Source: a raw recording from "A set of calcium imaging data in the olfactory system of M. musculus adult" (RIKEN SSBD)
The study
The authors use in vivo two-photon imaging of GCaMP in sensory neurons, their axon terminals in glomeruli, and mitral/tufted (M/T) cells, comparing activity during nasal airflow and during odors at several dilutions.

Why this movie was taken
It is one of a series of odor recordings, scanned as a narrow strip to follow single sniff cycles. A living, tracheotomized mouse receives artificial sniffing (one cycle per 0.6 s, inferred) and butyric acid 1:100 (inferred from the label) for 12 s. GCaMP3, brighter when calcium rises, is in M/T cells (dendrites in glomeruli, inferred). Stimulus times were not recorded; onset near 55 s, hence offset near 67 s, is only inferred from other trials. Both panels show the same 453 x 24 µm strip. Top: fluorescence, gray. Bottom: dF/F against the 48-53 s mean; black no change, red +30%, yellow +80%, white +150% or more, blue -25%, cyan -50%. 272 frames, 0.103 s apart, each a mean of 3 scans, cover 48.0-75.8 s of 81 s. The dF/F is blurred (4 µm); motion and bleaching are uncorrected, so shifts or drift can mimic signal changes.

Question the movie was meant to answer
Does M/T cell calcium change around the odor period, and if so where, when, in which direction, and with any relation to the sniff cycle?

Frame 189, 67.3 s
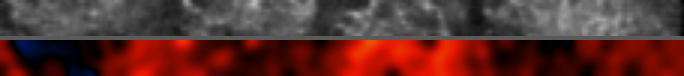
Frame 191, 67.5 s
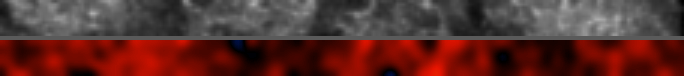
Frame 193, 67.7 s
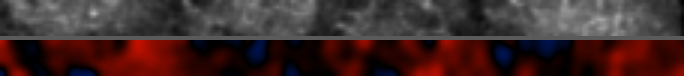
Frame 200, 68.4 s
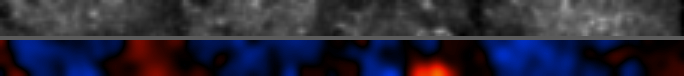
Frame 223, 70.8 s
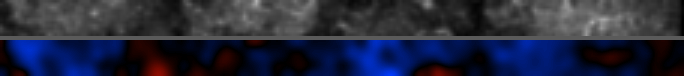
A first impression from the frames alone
The strongest odor responder stops following the airflow after odor while its neighbours keep cycling. Seen: the fourth glomerulus swung with each sniff before odor and up to about 67.0 s. From about 67.5 s it slides to about 8-13% below its pre-odor mean and keeps only a trace of the rhythm to 75.8 s. The farthest glomerulus keeps a swing of about 14% over the same cycles. My notes on the three other trials record the same loss. Inference: sensory axons that were driven hardest may be adapted or depressed and so no longer transmit the airflow signal, or lasting local inhibition clamps these M/T tufts. Either would be an aftereffect confined to the odor-tuned channel, leaving it blind to airflow for at least 8 s. A depth shift can lower the level and could dilute the rhythm, because the fine processes there also blur after odor.

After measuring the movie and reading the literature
One odor-driven glomerulus nearly loses its airflow rhythm
In all four recordings of one spot in a living mouse's olfactory bulb, one strongly odor-driven glomerulus lost 70-85% of its sniff-by-sniff calcium rhythm for at least 8 s after 12 s of butyric acid, while the other measured regions lost less, from 10 to about 60%.

What is missing comes first. No movie images the sensory input or a calcium-insensitive label, and no clean-air or weak-odor trial was available. The cause is therefore untested, and the evidence is one glomerulus in one field, over four trials of one odor label.

What is seen is solid. Before odor, the whole strip follows artificial sniffing at about 1.67 Hz. After butyric acid, the claimed glomerulus keeps 30, 18, 18 and 15% of its rhythm, the lowest region in 4 of 4 trials. The loss appears within one to two seconds of the inferred odor end and lasts until the excerpt stops. The neighbours do not simply carry on: the first two glomeruli keep 69-90%, the rightmost 39-59%. The effect is graded, with one glomerulus at the extreme.

Processing is unlikely to have produced it. Averaging three scans removes 5% of such a rhythm everywhere; gamma and black clipping make no difference. The glomerulus stays within about 0.2 um and keeps its fine contrast in 4 of 4 trials, although its pattern correlation dips to 0.69-0.90 just after odor, so a small axial shift is not excluded. Its brightness also falls, to 0.64-0.76 of the pre-odor level, and rhythm kept correlates loosely with level across regions (rho 0.37-0.71). Yet the rhythm is already missing near baseline brightness in 3 of 3 trials that allow the test, and part of the right glomerulus falls to 0.77-0.79 while keeping about half.

Why this glomerulus is open. Odor adaptation of its sensory input is the most economical inference (about 45%), given that habituation after prolonged odor is mainly peripheral (PMC4585128). Against it, the leftmost glomerulus declines most during odor but keeps its rhythm, whereas the affected one declines about least. Local inhibition or hyperpolarisation is nearly as likely (35%), but the suggestive bright structures at its edge outlast the tufts clearly in only 2 of 4 trials. Nor is drive strength a sufficient rule: the dim zone beside the first glomerulus responds about as strongly in relative terms and keeps 56-68%.

Pre-odor rhythm is similar in all four trials, so the loss is not permanent, though recovery was never watched.

The likely source, Iwata and colleagues 2017, could not be read and may plot these traces. Against the nearest opened paper, PMC4585128, what remains new is that a plain-airflow rhythm, not a second odor response, is lost within seconds and unequally between neighbouring glomeruli. That is a new case of a known kind. Imaging sensory terminals through odor offset, with clean-air trials, would decide between input and inhibition.

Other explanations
1. Lasting local inhibition or after-hyperpolarisation of G3's M/T cells, about 35%. For: undershoot; G3 loses most without declining most during odor. Against: in PMC8059884 suppression mostly followed glutamate loss. A hint that I first counted for it is weak: small structures at G3's lower edge stay bright after the tufts fall (68.4-70.5 s) in 2 of 4 trials (1.54 and 1.85 of baseline), slightly in a third (1.12), not in the fourth (0.90), yet rhythm loss is greatest in that fourth trial. Untested.

2. Low brightness hides the rhythm (indicator nonlinearity), about 8% as sole cause. For: G3 also has the lowest level; across six regions, rhythm kept correlates with level at rho 0.37-0.71. Against: loss already present near baseline brightness in 3 of 3 testable trials; G4a at 0.77-0.79 keeps 46-59%.

3. Small axial shift, about 5%. For: pattern correlation dips to 0.69-0.90 just after odor and there is no reference label. Against: fine contrast kept in 4 of 4, shift about 0.2 um or less.

4. Weaker airflow after odor, about 3% as sole cause. It may contribute to the general loss, but cannot give G3's extra loss.

5. The pre-odor rhythm comes from trace odor in the air, so no mechanosensory signal is lost. Untestable here; a variant of the best explanation.

6. G3's residual is neighbouring light. Pooled phase moves closer to G1's, but single windows scatter from -21 to +42 degrees, so this is not established.

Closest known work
Nearest opened: PMC4585128 (passages). 30 s of odor reduces later glomerular odor responses (70% of baseline at 1 min, recovered by 6 min), mainly through peripheral adaptation. Same: glomerular loss after prolonged odor. Left as new: the thing lost is the sniff-locked rhythm in plain airflow, it is resolved cycle by cycle within seconds of offset, and it is unequal between adjacent glomeruli.

PMC8059884 (passages): M/T calcium and glutamate adapt or are suppressed together during odor. Post-odor airflow rhythm not described in the passages read.

PMC7378796 (passages): sniff-locking of sensory and M/T cells; no post-odor loss in the passages read.

PMC13116878 (passages): airflow contributes to basal glomerular activity; no seconds-scale after-effect in the passages read.

PMC6597857 (passages): artificial inhalation, clean-air responses rare.

PMC3610170 (passages): glomerular signals follow sniffs.

PMC5719977 (opened; no relevant passage returned): adaptation to background odor, per abstract.

Iwata 2017: not available.

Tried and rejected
'The glomerulus driven hardest loses most': not supported as a rule. The gap zone's dF/F equals or slightly exceeds G3's in 2 of 4 trials (1.43 v 1.41; 1.22 v 1.21) and is close in the others (1.32 v 1.48; 1.32 v 1.36), yet it keeps 56-68%; it is dim and of uncertain identity, and still bright from odor. G2 responds more than G4b in 4 of 4 but loses less. Across regions, rho of rhythm kept with odor response is only -0.31 to -0.54 (n=6). Tiles give -0.53 to -0.57, but -0.15 to -0.24 (not significant) without G3.

'Confined to one channel' and 'neighbours keep cycling' unchanged: rejected, all regions lose some.

Block-bootstrap intervals were not used: in several regions they miss the point estimate.

Could processing have made it? Averaging 3 scans attenuates 1.67 Hz by 5% everywhere. Gamma and clipping do not alter the result. The dF/F blur was not used. The excerpt ends at 75.8 of 81 s, so it hides any later recovery but cannot create the loss. Single-plane imaging leaves a small axial shift possible.

